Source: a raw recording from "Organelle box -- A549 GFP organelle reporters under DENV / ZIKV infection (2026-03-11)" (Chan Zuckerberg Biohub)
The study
Live A549 human lung adenocarcinoma cells, each well carrying one GFP-tagged organelle marker, were imaged in 3D every 6 h on a spinning-disk confocal, uninfected or infected with dengue or Zika virus. The collection allows organelle markers to be compared across these conditions.

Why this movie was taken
It is one of 9 dengue fields (well C1) with this marker; there are also 9 Zika fields (well D1) and 18 uninfected fields (wells A1, B1). It was not selected for what it shows and may be uneventful. Left: GFP-MAP1LC3B, a marker for autophagosomes, as a maximum projection that may not span the cells' whole depth, with gamma 0.7 and fixed contrast; the brightest parts can saturate. Right: label-free phase of the same field, one plane, reconstructed from brightfield. Scale 0.353 µm per pixel. Four frames, at 0, 6, 12 and 18 h after the first; filming began a few hours after virus was added, exact time and dose not given. No channel reports which cells are infected. Cells can move, divide or detach unseen between frames. Bleaching, drift and focus were not corrected. Fields of one well may overlap and are not independent replicates.

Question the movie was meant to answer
Do the distribution and brightness of GFP-MAP1LC3B, or the cells' appearance in phase, change over 18 h in a dengue-infected well, and if so how?

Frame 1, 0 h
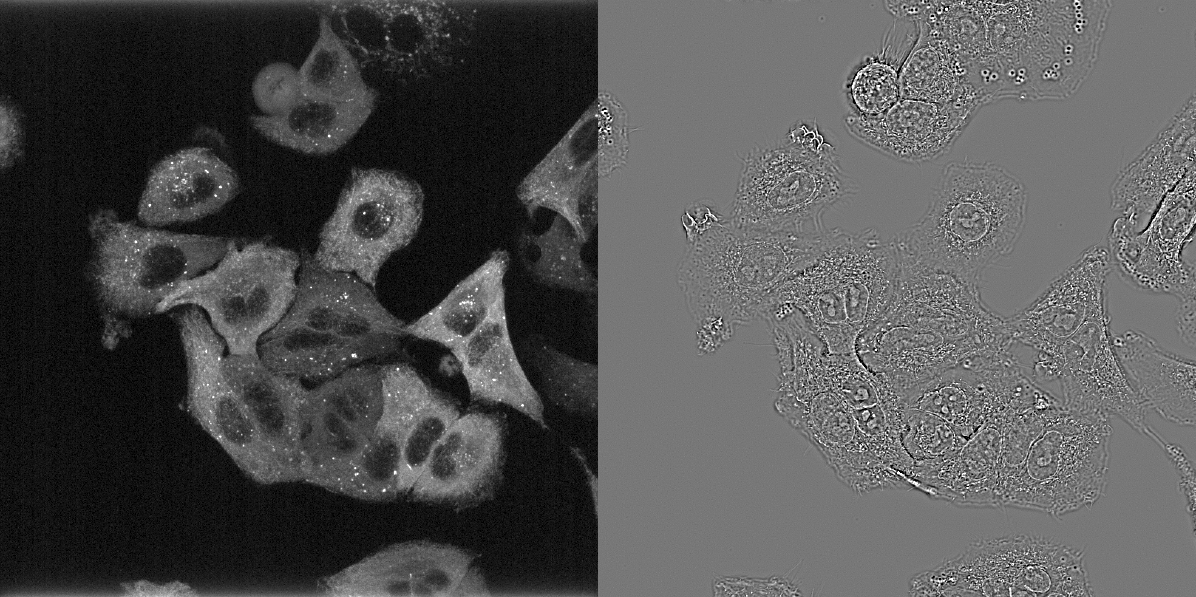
These A549 lung cells carry GFP-tagged LC3B, a small cytosolic protein that is conjugated to phosphatidylethanolamine on growing autophagosome membranes. Unconjugated LC3 is spread through the cytoplasm; lipidated LC3 concentrates in puncta, which disappear as autophagosomes fuse with lysosomes and their contents are degraded. A punctum count therefore reflects formation minus clearance, and cannot separate the two here. In other work dengue, which replicates on remodelled ER membranes, induces lipophagy, raises LC3 lipidation and puncta in A549 cells, and may later impair autophagic flux [PMC8540618]. The movie asks whether LC3 or cell form shifts over 18 h, though no signal identifies infected cells.

At this point, a few hours after virus was added, autophagy looks modest and uneven. Most LC3 is diffuse and largely excluded from nuclei, with scattered puncta. One cell at the upper left of the island holds a dense juxtanuclear cluster, whereas its smooth-looking neighbour has few. Diffuse brightness also differs between cells, probably because expression varies. Most cells are spread, with clear nuclei and nucleoli in phase. One rounded cell beside the upper pair is already in mitosis: it trails retraction fibres, LC3 fills it almost evenly with hardly a punctum, and a short bar that excludes LC3 is probably its chromosome plate. A flat, dim cell at the upper edge contains many puncta and refractile vesicles. Ruffled or blebbing material borders two cells. None of this can yet be attributed to dengue.

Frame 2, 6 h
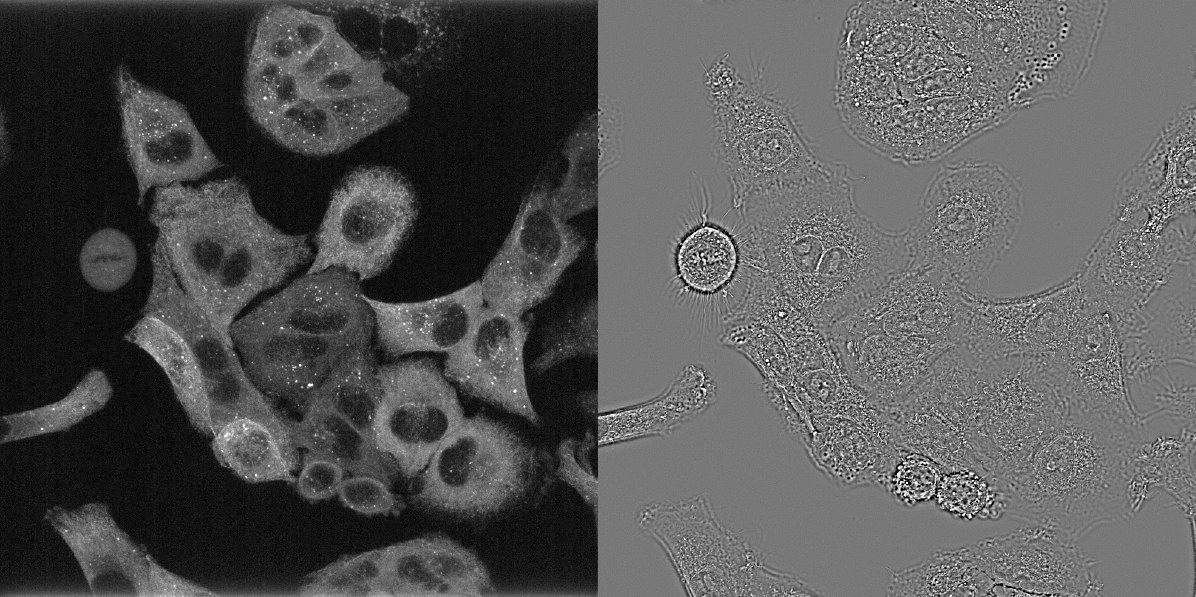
The population is still growing and moving, with no shift toward autophagosome accumulation; bright puncta are if anything sparser, roughly 8 per 1000 µm² of cell against 10 at 0 h, though phase detail is also softer, so focus may contribute. At the island's left edge a cell has reached metaphase: rounded and anchored by retraction fibres, it holds its chromosomes in a plate that excludes LC3. With the nuclear envelope gone, LC3 fills the rest of the cell almost evenly and few puncta stand out. Other work shows autophagosome synthesis repressed at mitotic entry, with CDK1 taking over the role of MTORC1 [PMC7138195], though a partial-depth projection could also miss puncta in so tall a cell. Two small, adjoining round cells at the island's lower margin are probably new daughters, but shrinking, dying cells could look similar.

Spread cells have crawled and rearranged. The upper group, two spread cells and one mitotic cell at 0 h, is now a compact cluster of about six nuclei, so its cells have probably divided, with or without others joining from outside the field, and it carries more puncta than before. What appears to be the juxtanuclear-cluster cell keeps its puncta, now finer, and the dim central cells keep theirs, while the neighbouring large cell remains nearly smooth. LC3 differences thus remain mainly between cells, with no clear dengue effect.

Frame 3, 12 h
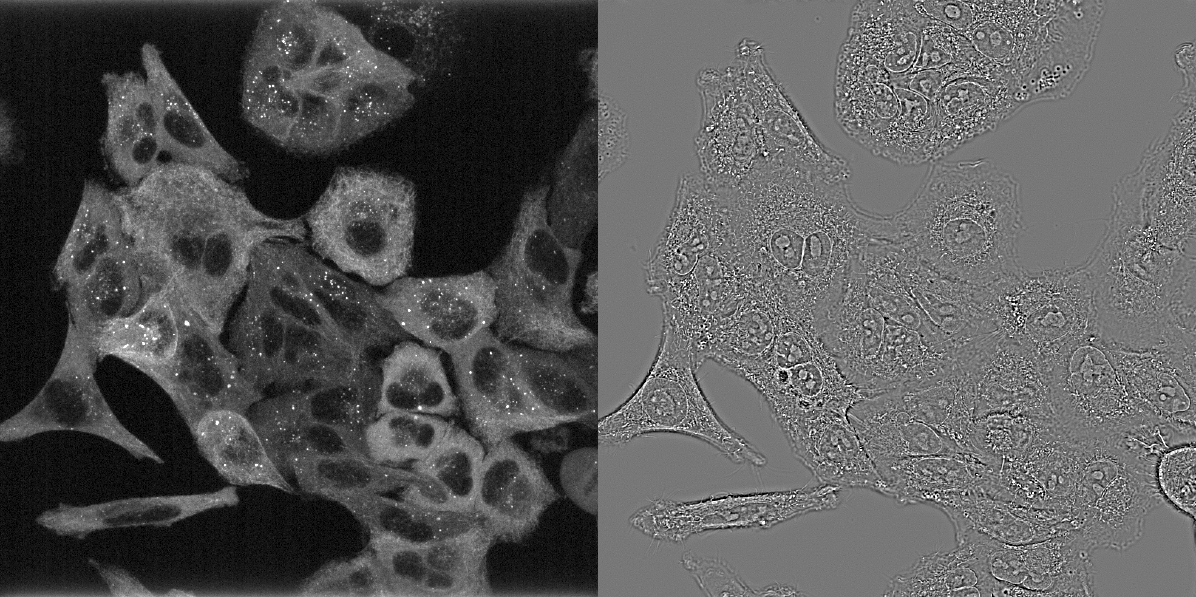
LC3 puncta are again more prominent than at 6 h, but over the whole field this is mostly a return: bright puncta number about 11 per 1000 µm² of cell, against 8 at 6 h and 10 at 0 h. Because nuclei are also crisper in phase, focus may explain part of the rebound. The clearer gains are in particular cells. The upper cluster has nearly doubled its puncta density since 6 h, and the bright left-edge cell has coarse juxtanuclear puncta, whereas the dim central cells are little changed and the large binucleate cell stays nearly smooth. Autophagosomes may be forming faster or clearing more slowly in the cells that gained, and dengue, crowding or nutrient depletion could each contribute.

The population keeps dividing. Two adjoining, punctate cells lie where the metaphase cell was, probably its daughters with autophagy resumed. Four compact, bright cells with few puncta replace two larger ones right of centre, suggesting further divisions. The small round pair is gone without obvious debris, which fits respreading daughters, though detachment is possible. At the right edge another cell is in mitosis, rounded and filled evenly with LC3 except for an oblique plate.

One dim cell with two adjoining nuclei, on the island's lower-left margin, now holds dark vacuoles tight against its nuclei that were not evident at 6 h, an early sign of stress. Widespread cell death is not evident.

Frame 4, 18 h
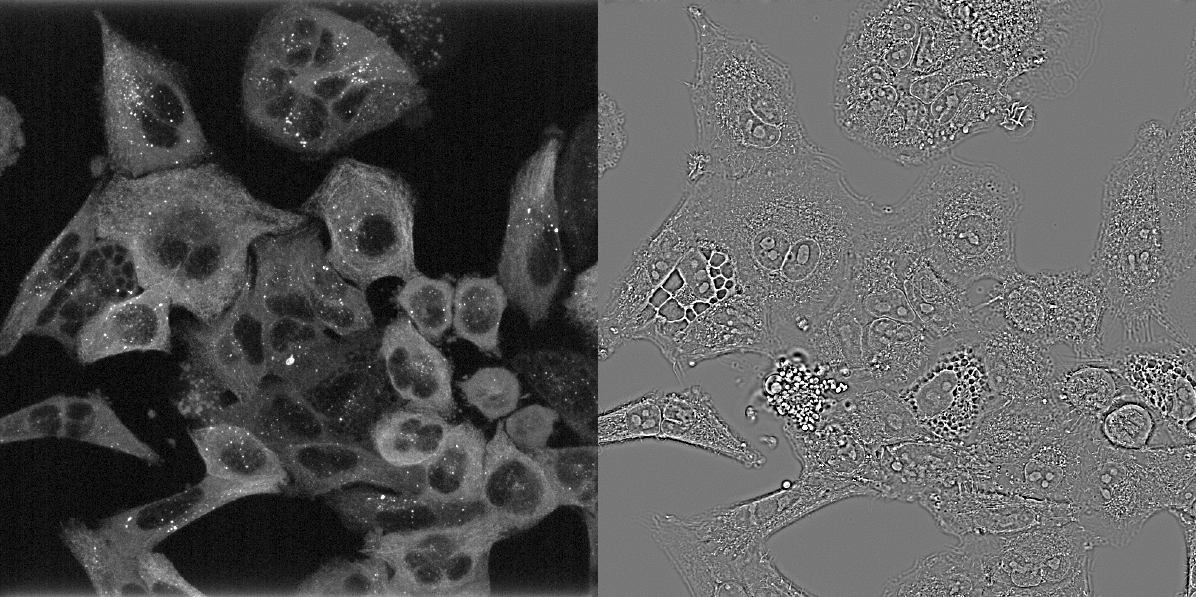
Some cells are now failing while others still divide, the clearest change in cell form so far. Large, clear vacuoles, up to about 9 µm wide, have opened in a left-edge cell, and crowds of smaller ones, about 2 µm, surround a central cell's nucleus and fill part of a cell at the right edge. The left-edge cell lies where the metaphase cell's probable daughters were at 12 h and may be one of them. Its vacuoles exclude LC3 and show no bright LC3 rim, so they are probably not enlarged autophagosomes; dilated ER or swollen endolysosomes are likelier. In other work Zika drives massive ER-derived vacuolation [PMC6971992], but stress could too, and infection is unmarked here.

At the island's lower-left margin a cell has broken into refractile blebs with dim LC3, consistent with apoptosis. It is probably the dim cell with two adjoining nuclei that had dark perinuclear vacuoles at 12 h, since the bright punctate cell just below it is still intact. The flat upper-edge cell has become densely granular, perhaps degenerating too.

LC3 puncta persist but do not rise again across the field. They are densest in the upper cluster, the cell directly above the large binucleate one, and the left-edge cell beside the vacuolated one. Two small, rounded pairs right of centre are probably new daughters. One pair is almost smooth, without clear nuclear shadows, as in or just after mitosis; the other has re-formed nuclei and fine puncta.

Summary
LC3B is spread through the cytosol until it is lipidated onto forming autophagosomes. Puncta therefore reflect formation minus lysosomal clearance. At 0 h, these A549 cells held mostly diffuse LC3 with scattered puncta that varied between cells, and one cell was already in mitosis. By 6 h they had crawled and rearranged, the upper group had grown to about six nuclei, and a metaphase cell showed nearly uniform LC3 with few puncta. Across the field, bright puncta numbered about 10, 8, 11 and 10 per 1000 µm² of cell at 0, 6, 12 and 18 h, a dip and return that softer focus at 6 h may exaggerate. Single groups changed more: the upper cluster gained puncta to 12 h, while a large binucleate cell stayed nearly smooth. Cell numbers grew, with probable daughters where the metaphase cell had been. One cell had dark perinuclear vacuoles at 12 h; by 18 h three others contained many clear vacuoles, the first had probably broken into refractile blebs, consistent with apoptosis, and the flat upper-edge cell looked granular. Most cells remained spread, and small round pairs suggested continuing division. Damage was thus local and late, within a growing population.

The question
The movie answers partly. LC3 distribution did not change lastingly over the field: puncta density at 12 and 18 h was close to that at 0 h, with gains confined to some cells. Median cell brightness fell only about a tenth by 18 h, with bleaching and focus uncorrected. Three uninfected fields overlap with this one: in two, puncta became sparser, and in the third they rose after 6 h at least as much as here. Nothing in LC3 is therefore attributable to dengue. Phase appearance changed most clearly between 12 and 18 h, with vacuolation and one probable death. Two other fields of the same dengue well also showed a newly vacuolated cell at 18 h, and such large clear vacuoles were not seen in the three uninfected fields. That makes a link to infection plausible but not shown, because infected cells are unmarked, such cells are few, and the dengue fields come from one well. Puncta without a flux measurement also cannot distinguish faster autophagosome formation from slower clearance.

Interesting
1. Three cells became vacuolated by 18 h, one of them perhaps a daughter of the metaphase cell. In the left-edge cell, the vacuoles reach about 9 µm, exclude LC3 and lack a bright LC3 rim, so dilated ER or swollen endolysosomes are likelier than autophagosomes. The vacuolation is certain, its origin and link to dengue are not. Imaging ER and LAMP1 markers, then staining for dengue NS3 or double-stranded RNA, would test both, with more fields of the uninfected wells counted.

2. The large binucleate cell kept few bright puncta throughout, at most about 4 per 1000 µm² against 11 to 19 in the dim central cells and upper cluster from 6 h on. It may have low autophagy or rapid clearance, or simply less visible puncta against bright diffuse LC3. The contrast is fairly clear, its cause unknown. Bafilomycin with a tandem mCherry-GFP-LC3 reporter would separate these.

3. The mitotic cells at 0 and 6 h and one round pair at 18 h were almost without puncta, a second round pair with re-formed nuclei had fine puncta, and the 6 h cell's probable daughters at 12 h were strongly punctate. Autophagy may fall during division and recover afterwards, as other work reports [PMC7138195]. Confidence is low, since lineage is inferred and round cells are tall. Full-depth imaging every few minutes with a chromatin marker would test it.

